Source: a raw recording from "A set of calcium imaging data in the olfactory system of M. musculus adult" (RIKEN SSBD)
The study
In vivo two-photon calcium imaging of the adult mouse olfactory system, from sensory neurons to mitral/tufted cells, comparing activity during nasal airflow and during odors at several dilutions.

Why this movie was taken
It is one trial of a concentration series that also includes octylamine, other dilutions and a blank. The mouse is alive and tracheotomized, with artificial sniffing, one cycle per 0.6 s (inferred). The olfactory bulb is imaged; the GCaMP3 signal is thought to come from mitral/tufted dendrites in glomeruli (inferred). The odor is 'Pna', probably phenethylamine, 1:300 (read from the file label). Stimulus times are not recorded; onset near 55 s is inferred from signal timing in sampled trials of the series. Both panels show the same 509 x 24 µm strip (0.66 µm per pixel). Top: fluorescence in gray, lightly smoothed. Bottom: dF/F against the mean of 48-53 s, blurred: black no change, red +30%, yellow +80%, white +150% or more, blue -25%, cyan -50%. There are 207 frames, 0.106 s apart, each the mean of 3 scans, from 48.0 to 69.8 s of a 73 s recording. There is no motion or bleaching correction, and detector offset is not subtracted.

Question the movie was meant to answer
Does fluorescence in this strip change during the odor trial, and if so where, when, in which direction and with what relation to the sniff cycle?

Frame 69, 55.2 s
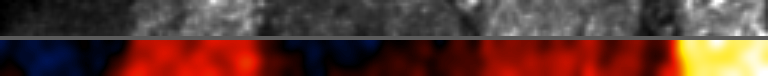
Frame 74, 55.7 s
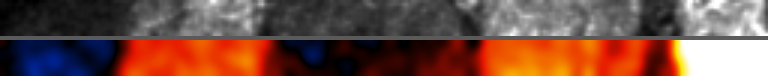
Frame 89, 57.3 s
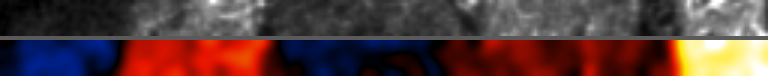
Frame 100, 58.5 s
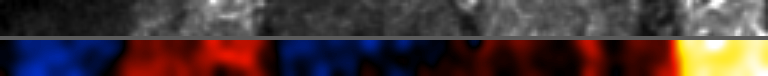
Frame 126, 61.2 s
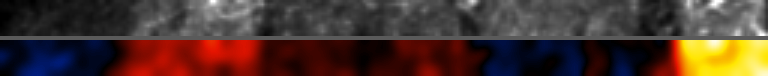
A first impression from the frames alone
The far-end neuropil is suppressed and loses its sniff rhythm while the adjoining patch keeps cycling strongly. The frames show this territory below its mean from about 55.2 s, 8-11% low through most of the response, with a sharp border at the excited patch. My measurements put its sniff swing at about 3% at rest and under 1% during the response. It stays low after the broad neuropil has faded and begins to recover at about 61.2 s, when the most distant and strongest responder collapses, so its course follows that responder better than the broad neuropil. Lateral inhibition is well known in the bulb. Inference: odor-recruited inhibition, or reduced airflow drive, removes both the mean signal and the sniff-locked part. A weaker dose repeats it and a blank does not, which argues against chance drift. Uncorrected offset in dim tissue means the true fractional drop may be larger.

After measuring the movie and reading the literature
One odor nearly silences a patch's sniff rhythm
In one mouse, an odor that excites neighbouring patches of the olfactory bulb makes a dim patch at the edge of the view fall below its resting level and nearly stop pulsing with each artificial sniff, in both trials with that odor, while a different odor excites the same patch strongly.

Axon imaging, GABA block, a focus-shift control and repeated trials are needed to fix the cause and cannot be done on these files. What follows is one mouse and one trial per condition.

At rest, four of five regions of this strip pulse clearly with the artificial sniff. During 'Pna' the far dim end falls below rest and nearly stops pulsing. This is seen in 2 of 2 Pna movies, in 0 of 1 blank and in 0 of 2 octylamine movies, where the same territory is strongly excited. It is therefore responsive tissue, most likely a glomerulus with its own tuning, rather than inert neuropil.

At 1:300 the mean falls 8.8% and the sniff amplitude goes from 3.0 to 0.5, above an off-peak level of 0.2. At 1:900 the loss is only partial (2.74 to 1.15). The pulse is missing from the first odor sniff. The adjoining patch keeps its absolute swing at 1:300, so air still moves.

Could processing have made it? The three-scan averaging trims a 1.67 Hz rhythm by about 5%, equally before and during odor. The 4 um blur matters only near the border; the far half of the territory shows the larger loss (gray 11.0 to 1.0, near half 10.7 to 2.1). The gray panel, scaled independently, agrees. An additive offset cannot change the ratio of absolute swings. Lateral shift is under 0.05 um; depth was not tested.

Is it one event? Largely, by inference. Stopping the resting transients would explain about three quarters (1:300) or nine tenths (1:900) of the drop at the fitted decay, though that decay comes from the same fall. Against it, two other regions drift equally low in the blank and keep about 0.8 of their swing, and the middle region loses a third of its swing at 1:300 with little change in mean. Low mean with reduced swing also occurs in other territories: all 14 of 14 low windows during odor, in 3 of 5 regions, have 0.07-0.57 of resting swing, but low windows after odor range up to 0.95.

The first reader's link to the strongest responder is not supported. At the weaker dose the territory is back at rest while that responder is at +166%; at the stronger dose it is still at -14% when that responder has ended.

The nearest paper opened, PMC11908152, already reports odor-specific suppressed M/T glomeruli that scale with excitation. What remains is the measured loss of airflow rhythm. Bulbar inhibition and reduced sensory input both fit. The likely source paper could not be opened.

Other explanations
1. Reduced sensory input (receptor neurons inhibited by the odor, or their axons inhibited): FOR odor-specific sign, first-sniff onset, mean and rhythm falling together; AGAINST nothing measured; untested; about 0.4.
2. Suppression driven specifically by S: FOR correlation in Pna 1:300, A-S -0.89 against A-E -0.46 (but A-B -0.84). AGAINST, in both doses at odor end: in 1:900 A's one-cycle mean is -2% (rest -8 to +7%) at 60.9-61.5 s while S is +166%; in 1:300 A is still -14% at 62.8-63.4 s when S is +1%. In 1:900 A-E -0.91 and A-S -0.93. S is strongly excited by octylamine while A is excited. About 0.1.
3. Global loss of airflow: AGAINST B keeps its absolute swing and S gains a large one in Pna 1:300; about 0.03. Odor-period loss of swing in C (a third) is a small point for it.
4. Motion or focus: AGAINST reference shift under 0.05 um, opposite signs at one border, texture returns (r=0.99), absent in blank. FOR, weakly: texture correlation of A falls to 0.79 (1:300) and 0.83 (1:900) during the odor, which dimming of unequal elements also gives. Depth was not tested directly. About 0.03.
5. Offset, noise, black clipping: AGAINST an additive offset cannot change the ratio of absolute swings (0.53/3.00); clipped pixels under 0.3%; under 0.02.
6. Drift: AGAINST blank 5.2 s means of A span -0.9 to +2.4% and swing never falls below 2.6; under 0.02. Other regions do drift by 10% in the blank.

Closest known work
NEAREST, opened: PMC11908152. Two-photon imaging of M/T glomeruli: 14% of 915 categorised glomeruli only decrease with concentration, suppression scales with excitation in the same field, and category depends on odor. Same: suppressed territory beside excited ones, deeper at higher dose, odor-specific. Left as new here: the size and first-sniff timing of the loss of sniff-locked swing in the suppressed territory, which the passages I read do not measure. Also differs: awake, freely breathing.
PMC6597857 (opened): artificial inhalation; suppression in 9% of MC and 2% of sTC odor pairs; more reported at 2 Hz artificial inhalation. Differs: cells, 0.25 Hz.
PMC7378796 (opened): resting sniff-locking in OSN axons and M/T cells.
PMC13116878 (opened): resting glomerular activity partly airflow-driven.
PMC7335155 (opened): antagonism in sensory neurons; cites Inagaki et al. 2020 on inhibition in mouse OSNs (not opened).
PMC12236928 (opened): M/T cells of later glomeruli suppressed by earlier ones.
PMC3610170 (opened): sniff-locked M/T glomerular signals in anesthetized mice.
Economo et al. 2016 (PMC6474342; tried, not open): selective inhibition among glomeruli, known only through the papers above.

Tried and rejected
First colour decode: wrong blue scale, corrected in a check. Shift of rhythm to another frequency: not seen. Gain loss alone: rejected for A (10.8 to 2.1% of local mean). A single-frame 'rebound above baseline' in Pna 1:900 at 61.4-61.5 s, used in my earlier draft, is a sniff peak; replaced by one-cycle means. 'Loss of rhythm with suppression is general': narrowed. Counts over 3-cycle windows with gray mean below -5%: odor period 14 of 14 have swing 0.07-0.57 of rest (3 of 5 regions, 4 of 4 odor movies); windows starting at or after 61.2 s in odor movies range 0.25-0.95 (16 windows); blank 0.79-0.84 (4 windows). Unique dependence on S, motion, clipping, drift: rejected. Per-sniff values for A in octylamine, and for E after octylamine 1:900, are not usable.

